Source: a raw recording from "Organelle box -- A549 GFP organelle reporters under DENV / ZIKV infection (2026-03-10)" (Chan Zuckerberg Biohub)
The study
Live A549 human lung adenocarcinoma cells, each well carrying one GFP-tagged organelle marker (NPM1, H2BC21, ACTB, SLC3A2 or G3BP1), were imaged in 3D every 6 hours on a spinning-disk confocal in two uninfected control wells, a Dengue virus well and a Zika virus well.

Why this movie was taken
It is one of 15 Zika fields (well D3) with the ACTB marker, part of a systematic collection to compare infected and uninfected cells; it was not chosen for what it shows and may be uneventful. Left: GFP-tagged ACTB (actin cytoskeleton), the archive's maximum projection, which may not span the cells' whole depth; gamma 0.7, fixed contrast, brightest parts can saturate. Right: label-free phase reconstructed from brightfield, one plane. 0.353 µm per pixel. Four frames, at 0, 6, 12 and 18 h after the first; filming began a few hours after virus was added, dose not given. No channel reports which cells are infected. Cells can move, divide or detach unseen between frames. No correction for bleaching, drift or focus was added. Fields of one well may overlap and are not independent replicates.

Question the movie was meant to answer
Do the shape, number, attachment or ACTB signal of cells in a Zika-exposed well change over 18 h, and do any changes differ from those in uninfected wells?

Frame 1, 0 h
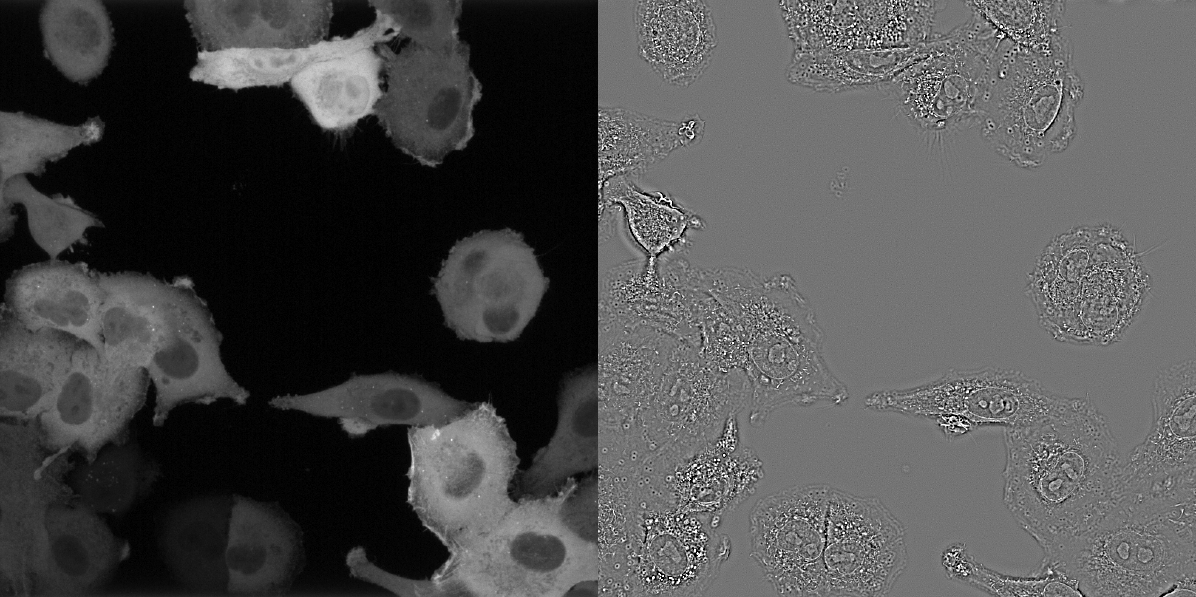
These A549 lung epithelial cells are mostly spread and attached a few hours after Zika virus was added, living as loose clusters and single cells with plenty of bare substrate between them. Beta-actin cycles between soluble monomers and filaments. Filaments under the membrane set cell shape, push out protrusions and, through adhesions, hold the cell down. The GFP tag reports both pools, so the diffuse cytoplasmic signal around darker nuclei is probably largely monomer, while the brighter rims, small spikes and ruffles mark filament-rich cortex, clearest along the free edge of the cell beneath the spindle-shaped one. That tapered cell looks polarised, as a migrating cell would, whereas the isolated disc-shaped cell has a spiky margin all round and more than one nucleus-like dark region, so it may be multinucleate.

ACTB-GFP level differs greatly between neighbours, even across the straight border of one touching pair, so brightness probably reflects expression or cell thickness as much as filament content. Zika is known to replicate on ER membranes and, in other cell types, to rearrange the cytoskeleton and eventually kill cells. The experiment asks whether shape, attachment or actin changes over 18 h. Nothing here identifies infected cells, and the varied shapes can occur in uninfected A549, so this is a baseline.

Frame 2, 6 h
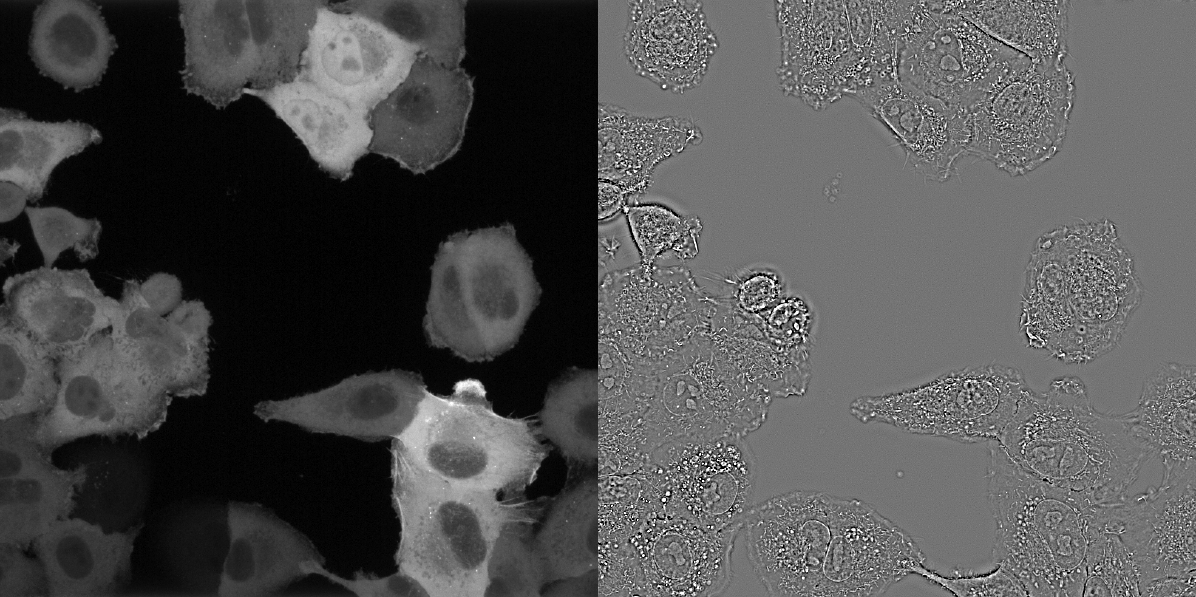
Over these six hours the cells remodel their actin and contacts but mostly stay spread. Beneath the spindle-shaped cell, the bright neighbour now carries straight ACTB-rich bundles near its margins, fine fibres reaching toward the adjacent cell and an intense cap on its free edge. Bundles like these usually bear myosin tension between adhesions. The cap is probably a ruffle or bleb-like protrusion, and the fibres could be either exploratory protrusions or retraction fibres. The spindle cell now meets this neighbour along a broader border, and in the upper cluster the elongated bright cell has become compact and polygonal.

In the left-hand cluster, the spread cell that held the outer pointed corner is gone, and two touching, rounded, high-contrast cells of similar size sit on that side of the cluster. One cell replaced by a matched pair is best read as a recent division, with daughters not yet respread; similar pairs occur in uninfected wells. Two cells losing adhesion together remains possible, since the division itself fell between frames. The isolated disc now shows an internal boundary between regions of unequal ACTB signal, so it may be two apposed cells rather than one multinucleate cell. None of this is specific to Zika.

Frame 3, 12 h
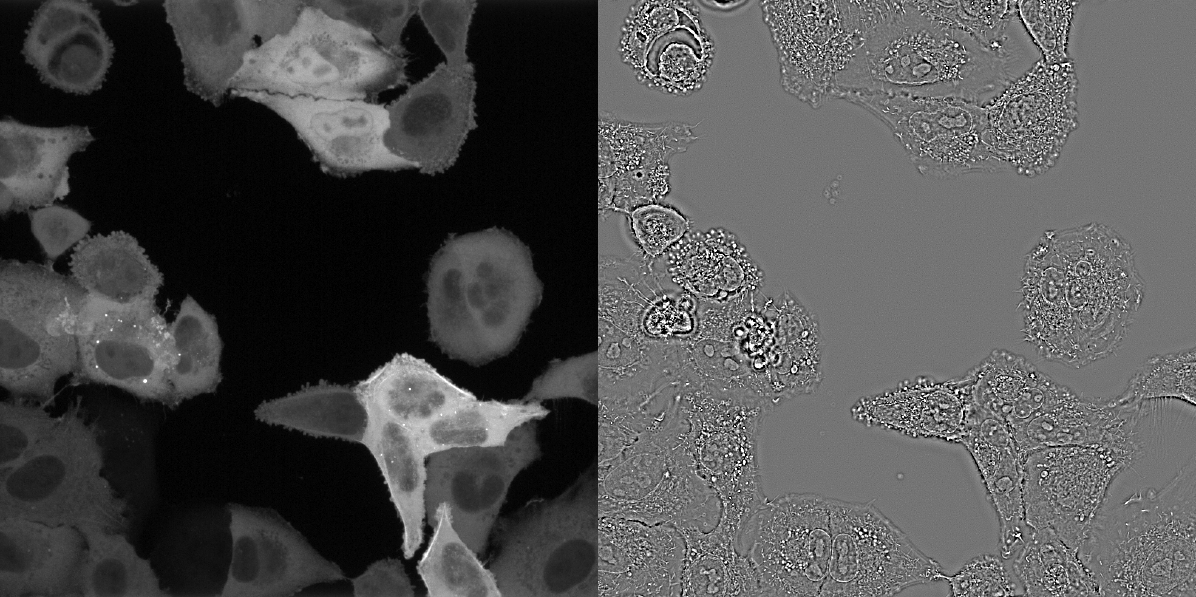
Cell remodelling now comes with probable cell death in the left-hand cluster. Two clumps of small, high-contrast globules sit on or among its cells, resembling the blebs and fragments of apoptosis. The rounded pair is no longer recognisable. Two clumps now lie among the surviving cells, so two members of the cluster probably died. These could be the pair or their older neighbours, because daughters could have respread in the interval. The cell between the clumps carries new ACTB puncta, possibly endocytic or engulfed material, and a rounded cell with a beaded margin sits above it.

The isolated cell above this cluster now contains a round body half-ringed by an ACTB-poor crescent, with the probable host nucleus pressed to the far side. That arrangement suggests an engulfed cell in a vacuole, as in entosis, where a crescent-shaped host nucleus is characteristic (PMC10907354). Smaller ACTB-poor spaces in the same cell leave general vacuolation as a serious alternative.

Beside the spindle cell, the bright group has lost its cap and drawn into a star with three nuclei where two were clear, so a division or an arrival is likely; a further bright cell has entered at the field edge. ACTB-rich bundles along its edges probably carry contractile tension. Short projections fringe many margins, and the upper bright pair has a jagged ACTB-poor gap along its border. None of this identifies infection.

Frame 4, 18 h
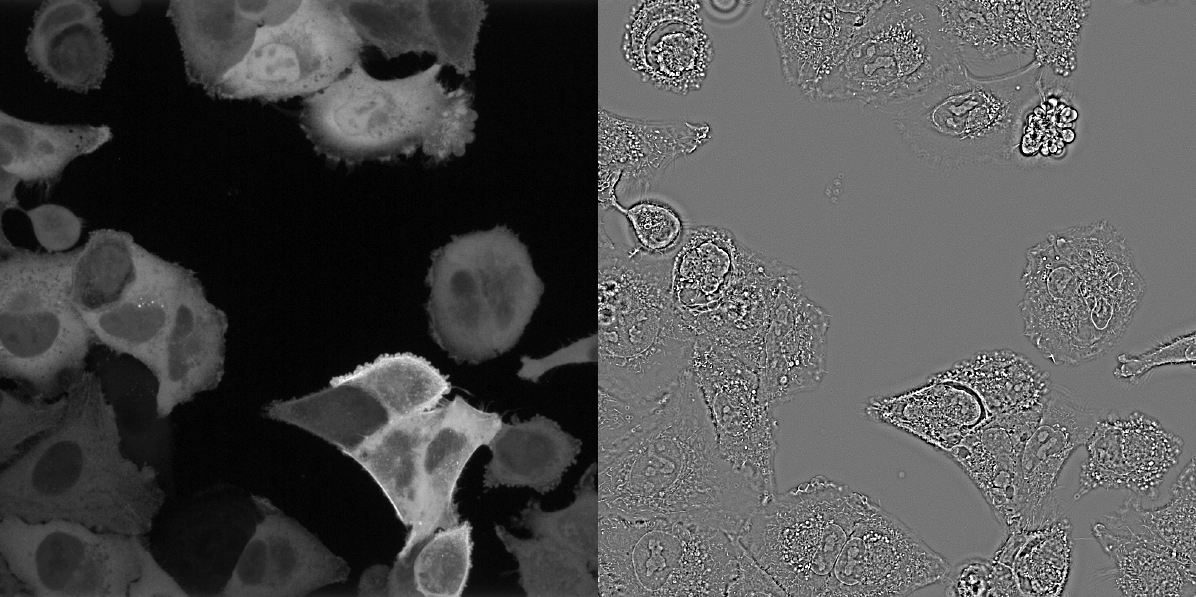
Most cells remain attached and keep remodelling, while another probable death appears in the upper cluster. There the lower cell of the bright pair has slid sideways, keeping a shorter, gap-riddled contact with its partner, and bare substrate has opened between it and the dim group above. On its far side, where a dim neighbour lay at 12 h, is a clump about 20 µm across of ACTB-containing globules, strongly contrasted in phase. The group above still shows its two nuclei, so the neighbour probably died in place rather than moved away. Such blebs form under forceful actomyosin contraction, which in apoptosis requires caspase cleavage of ROCK1 (PMC8087448).

In the left-hand cluster the globule clumps have largely gone, by detachment or engulfment, but dense remnants remain on or in two survivors. ACTB puncta are fewer and the survivors have spread. The rounded cell there is now bounded by an ACTB-poor crescent and a sharp rim within a brighter neighbour, either a second cell-in-cell figure or a vacuolated, overlapping cell.

The star-shaped group has compacted, and its top cell has a knobbly ACTB-rich margin and fine, probably retraction, fibres. The entosis-like body persists with a less distinct crescent, so degradation is not evident. The disc barely changes and keeps its internal boundary.

In the uninfected fields compared, cells spread over the same span without new blebbed clumps. That makes a virus effect plausible, but without infection labelling no single death can be assigned to Zika.

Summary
Beta-actin filaments shape A549 cells, power protrusions and, through adhesions, hold cells to the substrate; ACTB-GFP reports both filaments and monomer. At 0 h most cells were spread, in loose clusters or singly. By 6 h the group beside the spindle cell had formed ACTB-rich bundles and a bright cap, while a rounded pair, probably new daughters, replaced a spread cell of the left-hand cluster. By 12 h the bright group was star-shaped, probably under contractile tension. Clumps of globules, probably dying cells, lay in the left-hand cluster, where one cell carried ACTB puncta, and an isolated cell contained an entosis-like body. By 18 h the left-hand survivors had spread and most globules there had gone. The lower cell of a bright pair had slid along its partner, and a new blebbed clump lay where its dim neighbour had been. Most cells stayed attached throughout, so the population kept its adhesion and motility while about three cells probably died. Infection status remains unknown.

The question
Yes for change over time; partly for the comparison. Shape and contacts changed at every interval. Attachment was largely kept, with probable deaths at 12 h (left-hand cluster) and 18 h (upper cluster). Three uninfected fields from two wells also showed ruffles, rounded pairs, beaded margins and constant reshaping, so these are not signs of Zika. Two features did differ. New blebbed clumps appeared by 12 to 18 h in this field and two others of the Zika well, but in none of the three uninfected fields. The share of cell area with very strong phase contrast, which marks rounded, blebbing or vacuolated cells, rose from 1.7 to 3.6% here and also rose in the other two Zika fields (2.0 to 2.8% and 2.3 to 3.2%), but fell in all three controls (2.5 to 1.2%, 1.8 to 0.6% and 3.1 to 1.6%). Cell-covered area grew by about a sixth here, against a third to a half in controls, although one Zika field grew by about a third. ACTB was redistributed into bundles, caps, puncta and margins; its mean level fell about 9% here, within the scatter of the other fields. With one Zika well, few fields and no infection label, the difference fits a virus effect but could be a well or focus effect. In another study wild-type A549 cells largely survived six days of low-dose Zika, with RIG-I signalling protecting them (PMC7349056), so early death is not a given.

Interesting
1. The isolated upper-left cell holds a round body in a crescent-bounded space at 12 and 18 h, with its probable nucleus pushed aside, and a rimmed cell in the left-hand cluster looks similar at 18 h. Entosis or engulfment fits, but extra empty spaces at 12 h, and a cell packed with large vacuoles in another field of this well at 18 h, make vacuolation a real rival; Zika-induced vacuoles are described in neural progenitors (PMC9555206). Confidence in cell-in-cell is low to moderate. Full 3D stacks with membrane, LAMP1, ER and viral antigen labels, and ROCK inhibition, would test this.

2. ACTB puncta appeared at 12 h in a cell touching the probable corpses and were fewer at 18 h as the debris cleared, leaving dense remnants on or in survivors. Neighbours may be engulfing the dead, or the puncta may be endocytic actin or debris on top. Confidence is low. Annexin V, a pH-sensitive corpse dye and imaging every few minutes would separate these.

3. The isolated disc keeps an internal ACTB-rich ridge from 6 to 18 h, with one nucleus-like region on one side and several on the other. It is probably two apposed cells, one multinucleate or with a lobed nucleus, though the ridge could be cytoplasm between nuclei of a single cell. Confidence is moderate that several nuclei are present, low on their origin. Nuclear and membrane labels with faster imaging would help.

